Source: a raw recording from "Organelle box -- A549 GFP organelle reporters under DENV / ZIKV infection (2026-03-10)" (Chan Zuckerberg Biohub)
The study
Live A549 human lung adenocarcinoma cells, each well carrying one GFP-tagged organelle marker, were filmed in 3D on a spinning-disk confocal in two uninfected wells, a dengue-infected well and a Zika-infected well. With this marker there are 16 dengue fields (C5), 16 Zika fields (D5) and 29 uninfected fields (A5, B5).

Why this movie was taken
It is one of many fields in a survey of organelle markers during infection, and was not chosen for what it shows. It is a dengue field, well C5. Left: GFP-tagged G3BP1, a stress granule marker, as a maximum projection that may not span the cells' whole depth (gamma 0.7, fixed contrast; the brightest parts can saturate). Right: label-free phase of the same field, one plane. Scale 0.353 µm per pixel. Four frames, at 0, 6, 12 and 18 h after the first; filming began a few hours after virus was added, and the dose is not given. No channel shows which cells are infected. Cells can move, divide or detach unseen between frames. Bleaching, drift and focus are uncorrected. Fields of one well may overlap and are not independent replicates.

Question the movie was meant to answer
Does the distribution or brightness of G3BP1, or the shape and number of the cells, change over 18 h in a dengue-exposed well, and in which cells, compared with uninfected wells?

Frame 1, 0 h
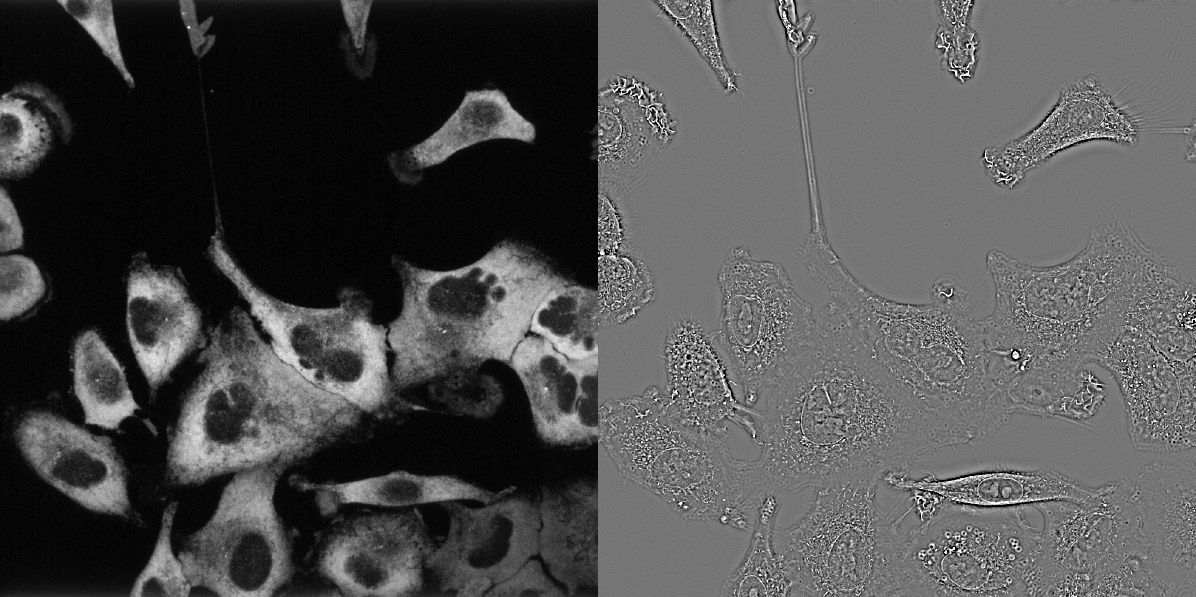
These A549 lung carcinoma cells carry G3BP1 spread through the cytoplasm, the state expected when translation is largely running. G3BP1 binds RNA, and when stress stalls translation, the mRNA released from ribosomes drives it to condense into stress granules. Dengue, a positive-strand RNA virus that replicates on ER membranes, could provoke this by activating the double-stranded RNA sensor PKR. In other work, though, flaviviruses often suppress granules, and a dengue non-coding RNA binds G3BP1 (PMC4081823). The experiment asks which outcome appears, and in which cells.

A few hours after virus addition, no cell shows an obvious set of stress granules. G3BP1 fills the cytoplasm and is largely excluded from nuclei; the few tiny specks in some cells are too sparse to call a stress response. Its level differs between neighbours, probably through uneven expression or cell thickness.

Most cells are spread and attached, with open ground for migration. A thread about 60 µm long joins one central cell to a lobed cell end at the field's upper edge, so it could be a retraction fibre or a bridge between two cells as well as an outgrowth. Several cells have lobed or fragmented nuclei with small satellite bodies, probably from earlier faulty divisions in this aneuploid line; uninfected cells of this line have them too, so they need no virus. One cell near the lower edge is full of phase-visible vesicles. None of these features identifies an infected cell.

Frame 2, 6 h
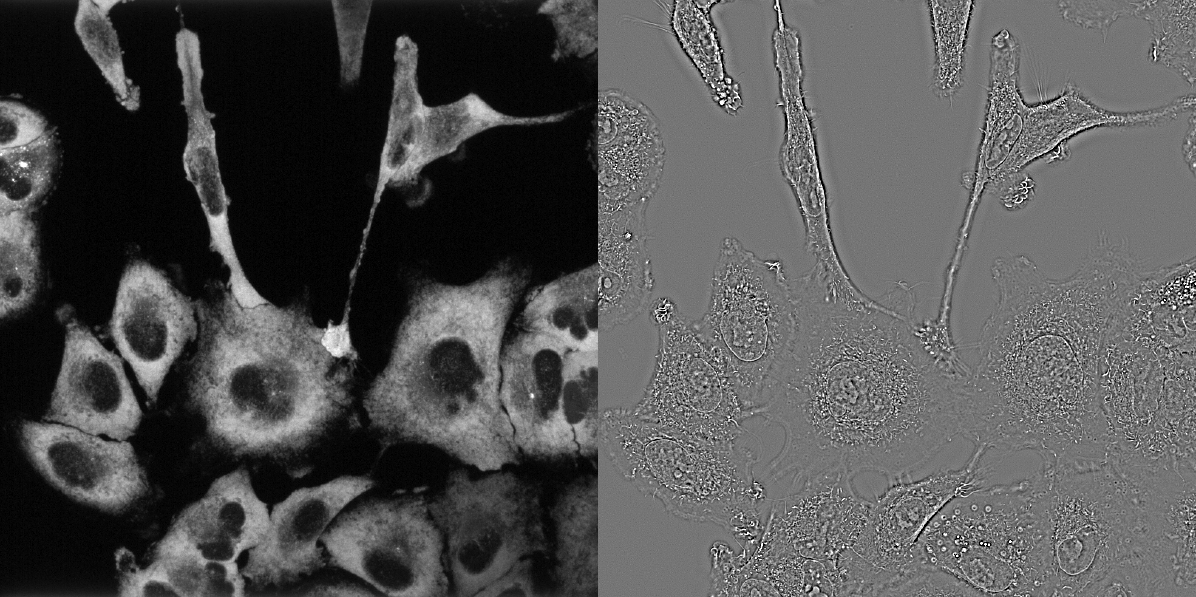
Most cells still keep G3BP1 dispersed in the cytoplasm, so there is no field-wide stress granule response. The exception is one cell at the left edge, which now holds several bright G3BP1 foci in a dimmer cytoplasm. These are candidate stress granules, perhaps formed after PKR-driven translation arrest, but one cell cannot separate infection from other stress. The few specks elsewhere remain too sparse to count.

The larger change is migration. A cell body with an elongated nucleus now lies along the path of the earlier thin process, and another cell in the open area trails a long tail back to the central group. With six hours between frames, I cannot tell which of them, if either, was the central cell with the fragmented nucleus. The tail ends in a compact, phase-dense foot where G3BP1 is bright throughout, probably cytoplasm piled up in a still-attached or retracting rear rather than a granule. The vesicle-filled cell remains spread and shows diffuse G3BP1, so its vesicles do not coincide with granule assembly.

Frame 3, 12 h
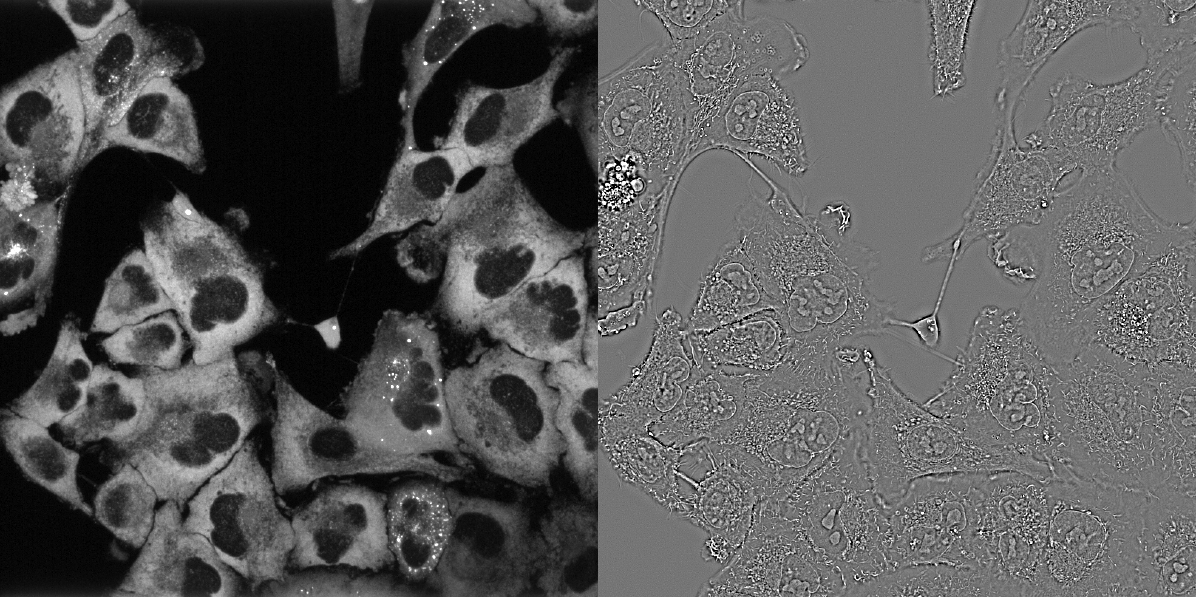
G3BP1 is now condensing in several cells while most neighbours keep it dispersed. A compact cell near the lower edge is packed with foci around its nucleus, a lobed-nucleus cell above it has a cluster beside the nucleus, and the left-edge group still holds foci. A cell at the upper right carries discrete bright foci scattered through its cytoplasm, as intense as any of these, while one at the upper left has only finer specks. This patchiness suggests stress within individual cells, perhaps PKR activation as viral RNA accumulates, but foci do not prove infection or translation arrest. A bright, vesicle-filled mass at the left edge is probably a dying cell or its remains.

Many nuclei are notched beside a zone where G3BP1 is dimmer. Flaviviruses, dengue included, gather ER into a perinuclear replication compartment (PMC10754076), which could exclude cytoplasm there. The Golgi region could do so as well, and some uninfected cells show both the notch and the dim zone, so neither marks infection.

More cells occupy the field, through division, migration or both. The former foot is now an apparently anucleate fragment on thin threads, holding one bright focus, which supports cytoplasm left behind by a retracting tail.

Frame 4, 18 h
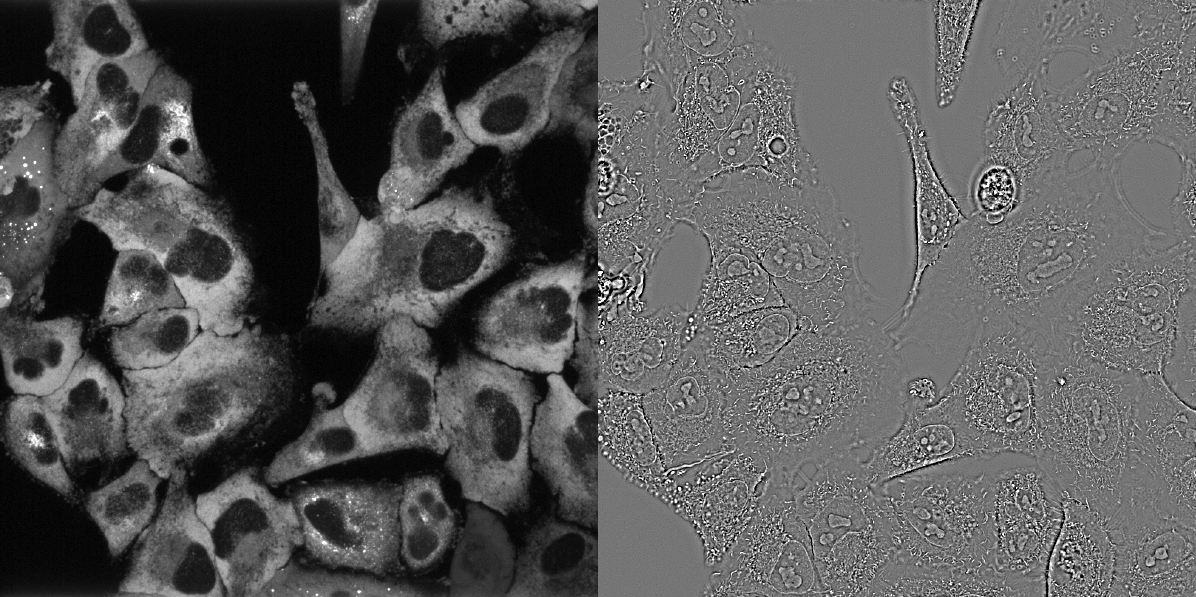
G3BP1 foci remain confined to a subset of cells, but which cells carry them has changed. The lobed-nucleus cell's site above the lower edge now holds diffuse G3BP1, while the cell beside it has a tight cluster against its nucleus. At the lower edge, one cell is now speckled throughout and its compact neighbour has only a few foci. Granules may have dissolved and reformed, as stress granules can when translation recovers and stalls again, but cells could also have swapped places.

Several new clusters sit on one side of the nucleus, unlike the scattered foci in the left-edge cell. These could be granules near remodelled ER, but also G3BP1 aggregates or signal in lysosomes, so foci alone are weak evidence of PKR activation.

A rounded, blebbed, granular cell with foci is probably dying, though mitosis is possible. The anucleate fragment has gone, and a spindle-shaped cell occupies the gap. Most cells still keep G3BP1 dispersed. In four uninfected fields over the same hours, cells carry only sparse specks, usually beside the nucleus, and none develops such scattered bright foci, while another field of the dengue well does. That makes dengue exposure a likely cause, though it does not show which cells are infected.

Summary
G3BP1 binds RNA and normally stays dispersed in the cytoplasm. When translation stalls, the released mRNA can drive it into stress granules. Dengue RNA could trigger this through PKR, although in other work flaviviruses often suppress granules, and dengue-2 did not increase them in HuH-7 cells (PMC4081823). At 0 h these A549 cells kept G3BP1 diffuse and outside their nuclei, with only sparse specks. By 6 h one left-edge cell held bright foci. By 12 h several cells did, most strikingly a compact lower-edge cell packed with them and an upper-right cell with scattered bright ones. At 18 h foci were still limited to a minority, but their locations had changed: some sites had become diffuse, while others carried new perinuclear clusters. This could mean granules dissolving and reforming, or cells changing places. Meanwhile the cells migrated, closed much of the open ground and became more numerous through division, immigration or both. A vesicle-filled mass at 12 h and a rounded, granular cell at 18 h suggest occasional death, not widespread loss.

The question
G3BP1 distribution does change: foci are nearly absent at 0 h, clear in one cell at 6 h, and present in several cells at 12 and 18 h, while most cells stay diffuse. Bright spots per cell-covered area rise about 2.4-fold from 0 to 18 h here and more in a second field of the dengue well, but stay level or fall in four uninfected fields, whose cells carry only sparse, mostly perinuclear specks. The foci are therefore probably linked to dengue exposure, although this is one dengue well and its fields are not independent replicates. Average brightness barely moves (median about 5% lower at 18 h, with uninfected fields falling 6–14%), and bleaching is uncorrected. Cell number rises, most clearly between 6 and 12 h, and the covered area grows from about 41% to 67% of the field; uninfected fields fill in by similar factors, so crowding is not a dengue effect. Cell shapes vary without a common cytopathic change, and lobed nuclei occur without virus too. The movie cannot say whether the responding cells are infected, because nothing marks infection. Six-hour gaps also prevent secure tracking of individual cells.

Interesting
1. Foci take two forms: scattered through the cytoplasm (lower edge and upper right at 12 h, left edge at 18 h) or clustered beside the nucleus (upper and lower left at 18 h). Both forms also appear in the second dengue field. The clusters could be aggregates or lysosomal signal rather than stress granules. The difference is clear; its meaning is uncertain. Stain for eIF3 or poly(A) RNA, LAMP1 and dsRNA, and test dissolution with cycloheximide.

2. Many nuclei at 12 and 18 h are indented beside a zone with dim G3BP1. Dengue concentrates ER in perinuclear replication compartments (PMC10754076), which might displace cytoplasm there, but the Golgi could too, and some uninfected cells show the same arrangement. Confidence in a viral cause is low. Stain NS3, dsRNA and a Golgi marker, and score how often the zone occurs with and without virus.

3. At 18 h an upper-left cell with clustered foci contains a round, phase-visible body that excludes G3BP1. It could be a vacuole or an engulfed dead cell, a weak guess. Membrane and DNA dyes with faster imaging would distinguish these.

